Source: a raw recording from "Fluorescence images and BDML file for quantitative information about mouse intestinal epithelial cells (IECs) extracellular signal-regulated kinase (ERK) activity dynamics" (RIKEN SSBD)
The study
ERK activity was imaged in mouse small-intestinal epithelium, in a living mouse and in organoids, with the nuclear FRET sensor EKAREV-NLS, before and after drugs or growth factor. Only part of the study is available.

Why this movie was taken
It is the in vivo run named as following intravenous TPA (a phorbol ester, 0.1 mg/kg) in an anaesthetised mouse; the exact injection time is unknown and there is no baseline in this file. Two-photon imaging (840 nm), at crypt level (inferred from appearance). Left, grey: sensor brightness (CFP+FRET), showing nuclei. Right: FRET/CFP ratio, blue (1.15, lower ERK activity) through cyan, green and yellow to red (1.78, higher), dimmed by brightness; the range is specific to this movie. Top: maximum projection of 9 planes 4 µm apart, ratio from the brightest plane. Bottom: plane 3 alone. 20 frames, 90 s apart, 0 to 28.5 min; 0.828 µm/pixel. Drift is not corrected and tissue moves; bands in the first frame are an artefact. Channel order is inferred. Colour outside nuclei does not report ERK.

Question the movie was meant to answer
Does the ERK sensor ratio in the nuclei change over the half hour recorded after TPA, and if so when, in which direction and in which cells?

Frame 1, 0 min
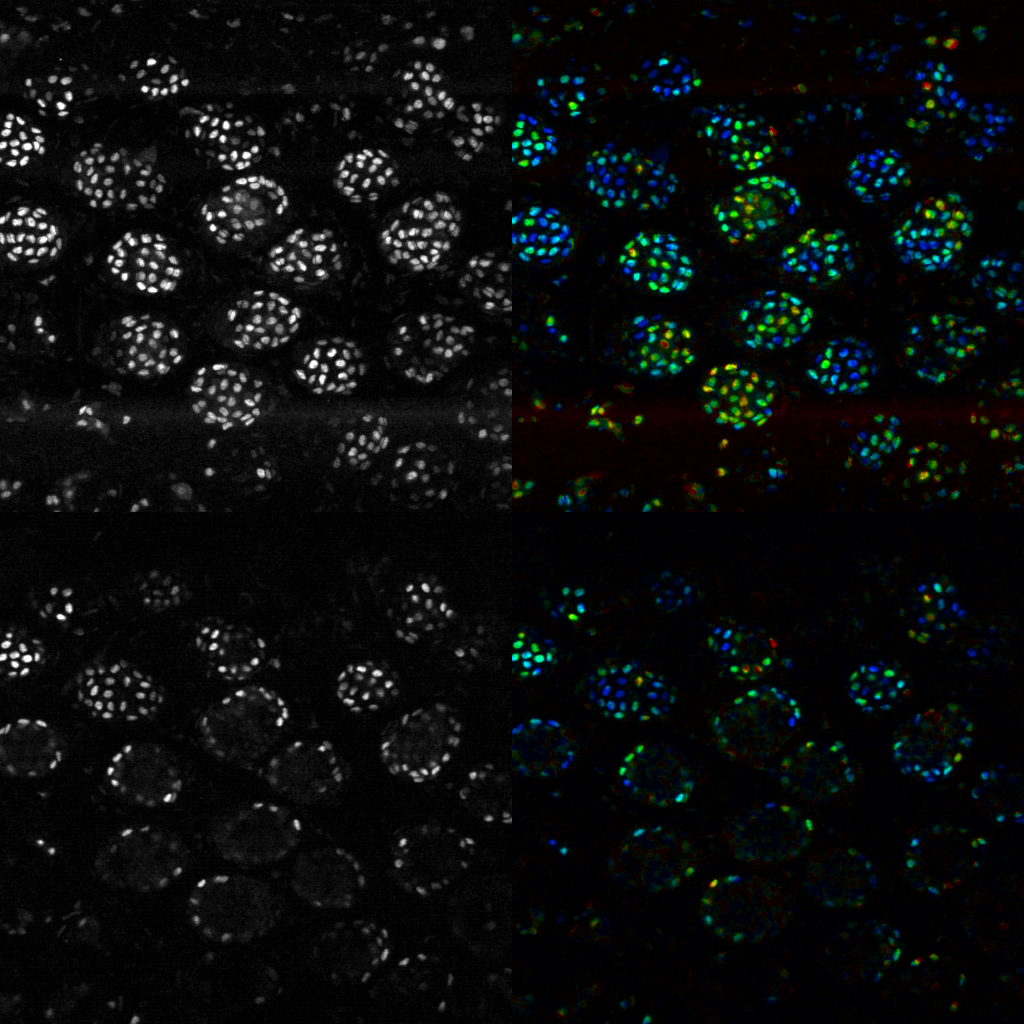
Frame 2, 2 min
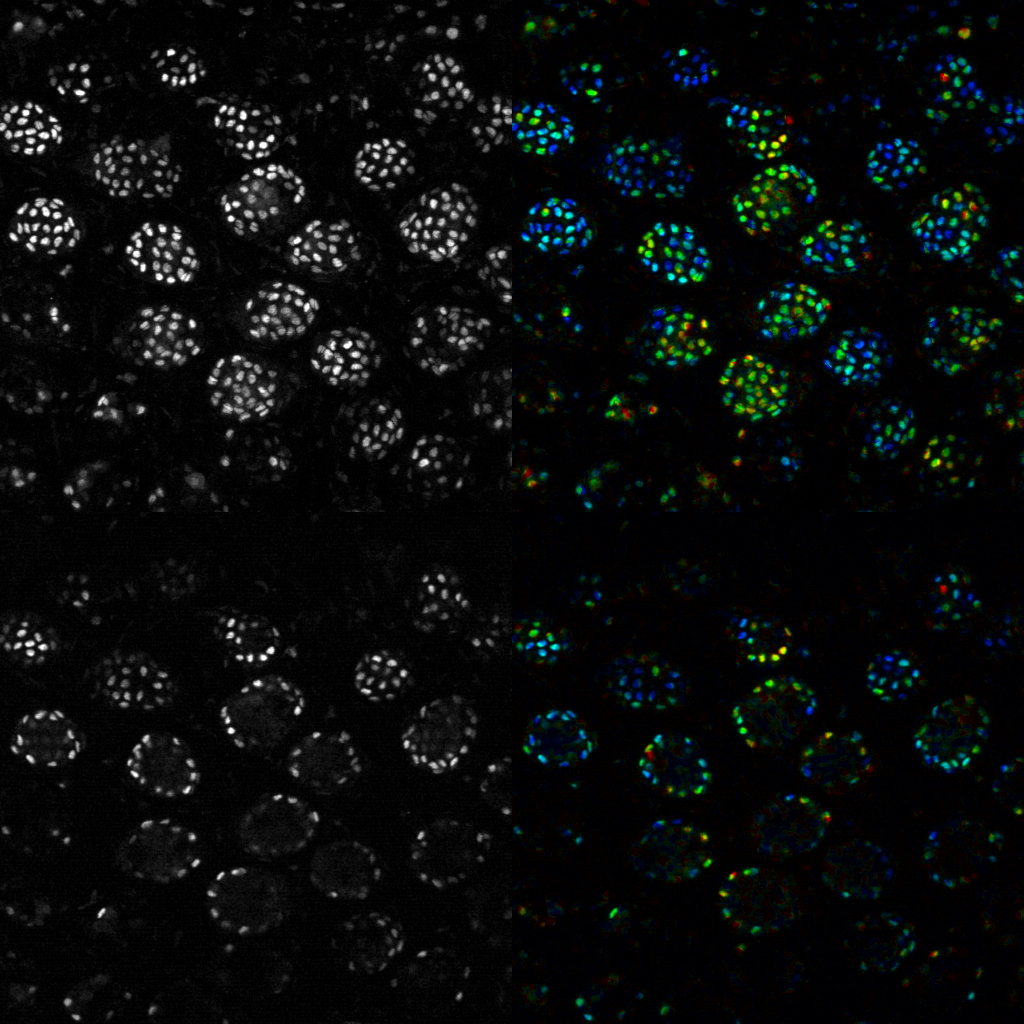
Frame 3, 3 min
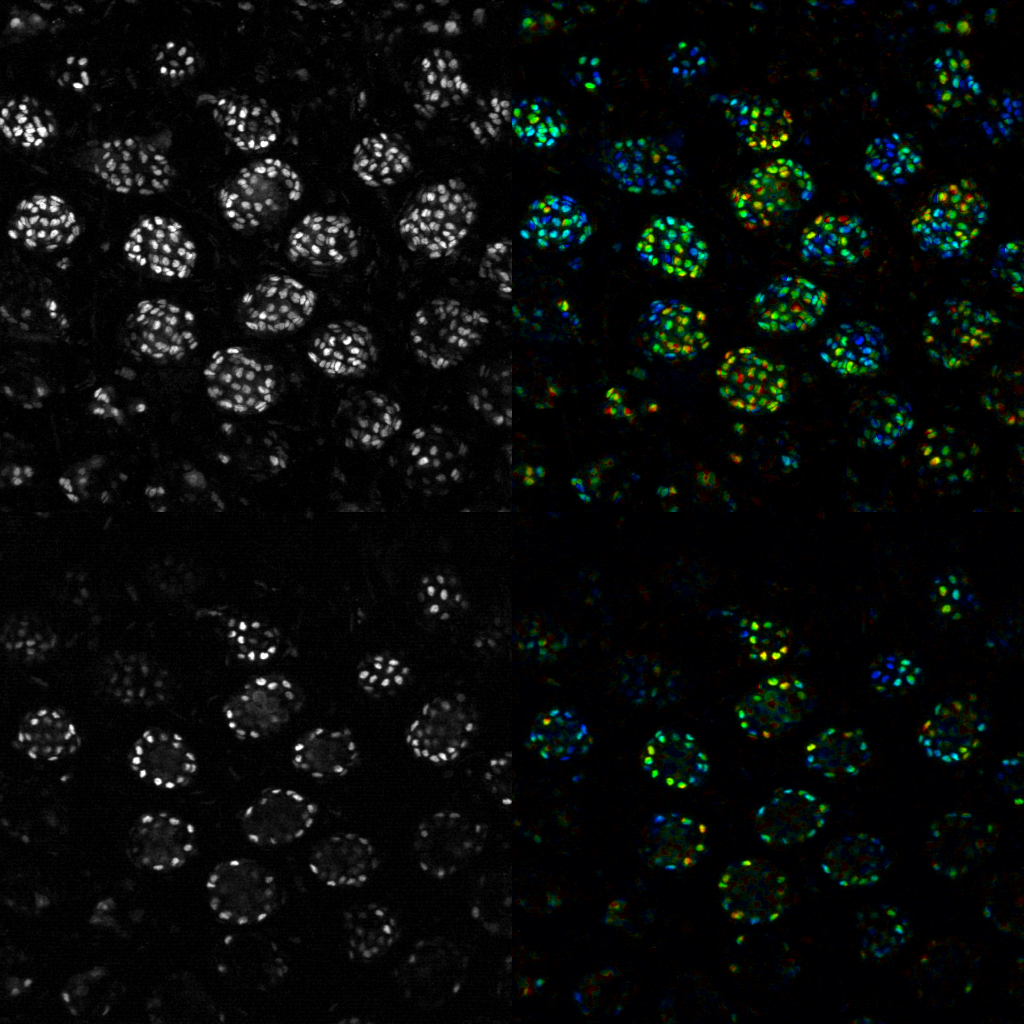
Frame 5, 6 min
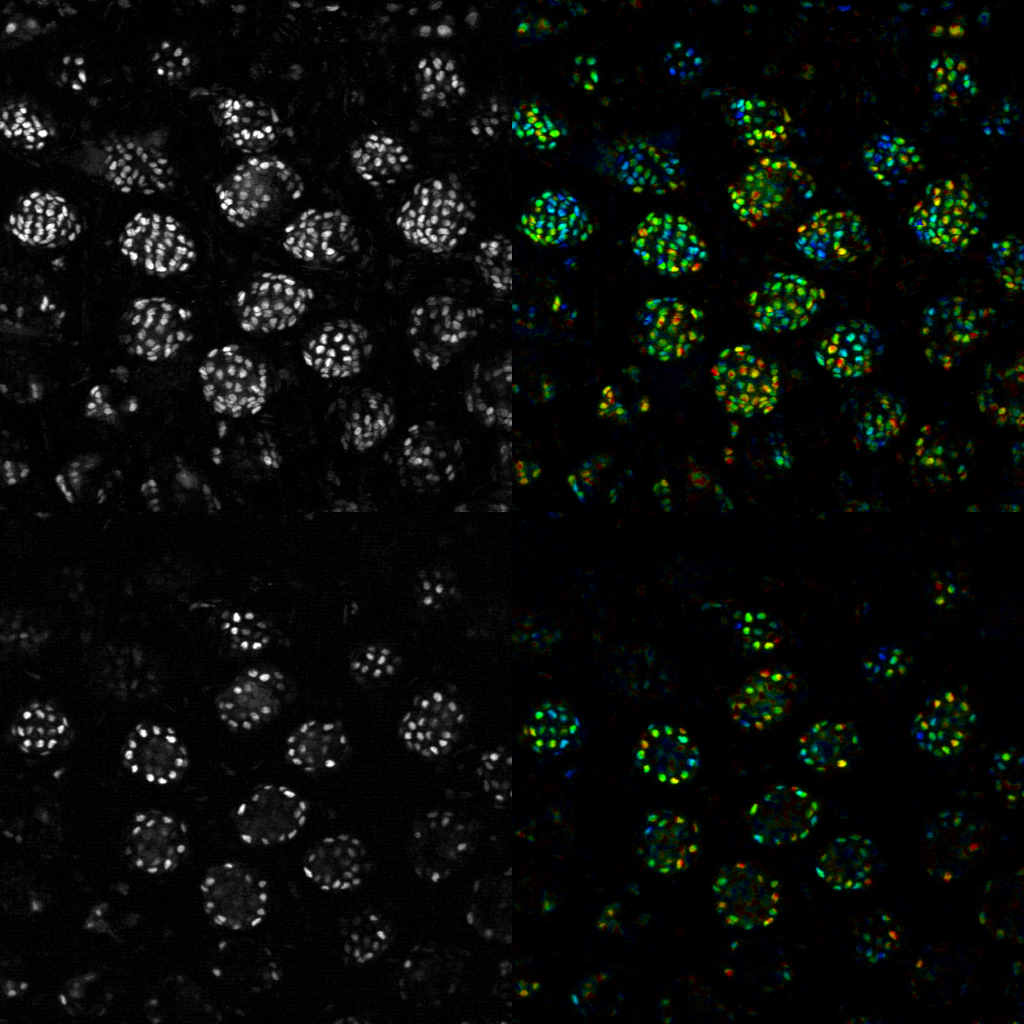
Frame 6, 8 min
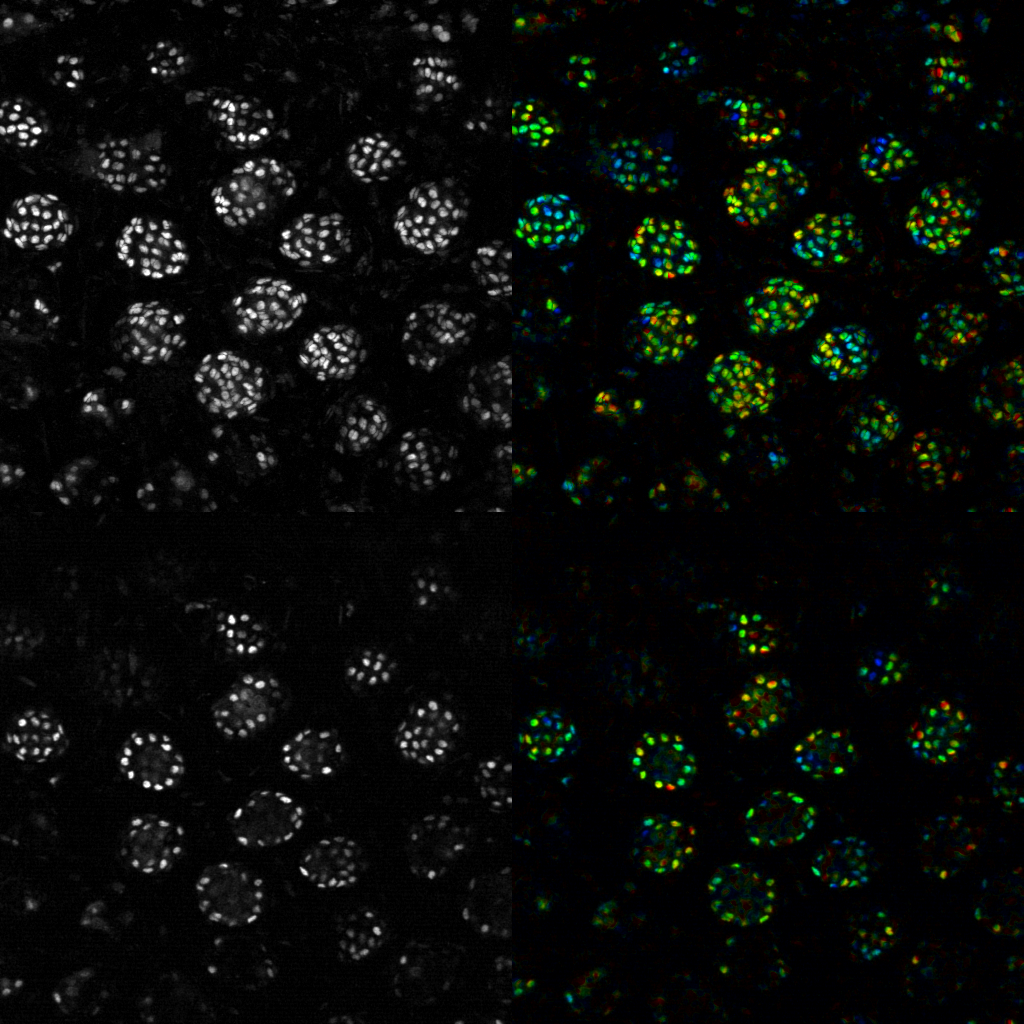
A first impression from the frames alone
Starting ERK state may follow which level of the crypt is sampled, because the tissue is tilted. Seen: at 0 min many upper crypts read low while lower ones include more intermediate and high nuclei. In plane 3 the broad upper-left, small top and small upper-right crypts appear as filled groups of nuclei, as expected near a blind crypt base or at a grazed wall, while many central and lower crypts appear as rings around a lumen. These filled crypts are also among those that lag or keep low nuclei. Established: Paneth and stem cells sit at the crypt base, with dividing progenitors above. Inference: some of what looks like crypt-to-crypt variation could be variation along the crypt axis, with base cells lower and slower. Exceptions weaken this: the small upper-central crypt holds high nuclei, and the far-left and right-of-lower-central crypts start low although they appear as rings. Depth-dependent scattering could also produce a ratio gradient.

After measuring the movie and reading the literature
Crypt level not shown to set ERK start
Gut crypts cut at their closed end tended to give a lower ERK sensor reading than crypts cut across the tube, but inside single crypts the cells at the closed end did not read consistently lower than the wall cells (lower in 8 of 19 crypts), so crypt level is not shown to be the cause.

The first reader proposed that crypts starting with a low ERK ratio look different because tilted tissue was sampled at different crypt levels, with lower, slower cells at the base. The tests that would settle this, a full z-stack, cell markers, a non-responsive sensor and a pre-TPA baseline, are not available.

The geometry is right for the crypts inspected. As the tissue shifted in z, two filled upper-left profiles faded almost away while several rings shrank and began to fill, as blind tips and tubes should. A flat tilt explains 40% of the level index.

The association is also there, between crypts. Crypts with more central plane-3 nuclei had a lower ratio in frames 1-3 (rho -0.72, 19 crypts), whichever crypt was left out; 6 of 7 filled crypts lie below the ring median. The sign held in 20 of 20 frames, reaching p<0.05 in 9, and in plane 3 alone in 20 of 20, with 5 below 0.05. Projection alone therefore does not create it. Two other level indices gave weaker, non-significant links (-0.42 and -0.28), upper against lower field is weak, and filled crypts did not consistently lag.

The axis explanation needs base cells to be lower than wall cells inside a crypt. Projection centre was lower than rim in only 3 of 12 ring crypts, 4 of 12 after haze adjustment, and 8 of 19 overall; late, 9 of 19. A planted deficit of 0.05 would have been found in 97% of runs, one of 0.03 in 62%. Following plane 3 as it moved along a crypt, the ratio fell with fill in 5 of 17 crypts. Against this reading, the centre was lower in 5 of 7 filled crypts, and plane 3 alone, free of projection, leaned the same way in 3 of 5 filled crypts with an interval including zero. The maximum projection mixes levels, relative haze was higher at the centre in all 12 ring crypts, and either could hide a small deficit.

What remains is a difference between crypts as units: about 30% of nuclear variance at the start, about 15% late, with rank nearly unchanged (rho 0.96). Its cause is untested: haze, optics and TPA timing all stay open in one field of one mouse.

The nearest paper, PMC5988836, reports the TPA rise in cells pooled from three crypts; the passages read do not compare crypt levels, and its supplements were unavailable. In organoids an ERK reporter stays active at the crypt base (PMC6606648). New here is only the crypt-level association; the proposed cause is not supported.

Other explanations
1. Axial position, base cells lower: about 12%. For: fill against ratio rho -0.72; centre lower in 5 of 7 filled crypts. Against: centre lower in only 3 of 12 ring crypts; no change as the plane moves. 
2. Optical depth, about 20% as a contributor. For: rank persists to plateau. Against: crypt ratio is not clearly related to nuclear brightness (rho -0.22, p 0.36), and stronger scattering of CFP should raise the ratio of deeper nuclei (established knowledge; stack direction is inferred). True depth was not available. 
3. Lumen haze raising the ratio in ring crypts, about 30%. For: relative background rises with ratio (rho 0.47) and falls with fill (-0.62); relative haze is higher at the centre in 12 of 12 ring crypts, which could hide a base deficit. Against: fill given background stays at -0.61, background given fill is 0.05; haze adjustment moves the ring difference only from 0.045 to 0.037. 
4. Uneven TPA timing at frame 1, about 25%. For: recording starts after injection and the ratio rises mainly over frames 2-6. Against: crypt rank is nearly the same late (rho 0.96). 
5. One field and choice of index, about 30% for the strength of the fill association. For: weaker indices. Against: stable to leave-one-out and cut-off. 
Rivals 2-5 can act together.

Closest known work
Nearest: PMC5988836 (opened, in part): same preparation; TPA raises the ratio and crypt cells pulse; no comparison by crypt level in the passages read. 
PMC6606648 (opened, passages): the FIRE ERK reporter in mouse organoids is strong in crypts, low in villus, and persists at the crypt base without EGF, likely through Paneth-cell EGF; slow reporter, in vitro; points away from a low base. 
PMC8807877 (opened, passages): phospho-ERK in Mll1-mutant crypts, active MAPK linked to transit-amplifying cells; no live ratio. 
PMC6387119, PMC7383902 (opened, passages): reviews of in vivo ERK sensor imaging; no base-to-wall comparison seen. 
PMC6155010 (abstract opening only): two-photon imaging of Paneth cells in live mice. 
Left as new: only the crypt-level link between a filled plane-3 profile and a low ratio, 19 crypts in one mouse, cause untested.

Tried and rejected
Ratio against x (rho 0.10) in frame 1. Crypt size against ratio (rho 0.40, p 0.09). Plane-3 share of each nucleus inside crypts: no clear effect. Nuclear brightness inside crypts: weak positive (mean rho about 0.15). Neighbouring crypts more alike than chance: no (0.093 against 0.098 shuffled, p 0.31). Dropping frame 1 with its band artefact left fill at -0.67; dropping edge crypts and those with few plane-3 nuclei left -0.62, n 12. Dropping four ring crypts with hazy or high centres gave centre minus rim +0.015 (-0.013 to 0.044), lower in 3 of 8; these four were chosen after seeing the values, so this is not used as evidence. An earlier z-motion test used frames 6-20 only, missing the largest shift; it was redone on all frames and on frames 1-8 (negative in 6 of 13, mean rho 0.12, p 0.45). Saturated pixels were under 0.3% and no consecutive frames were identical. Blue-end clipping, mean about 13% of each nucleus's pixels in frame 1 and 1-3% late, compresses low starting values.

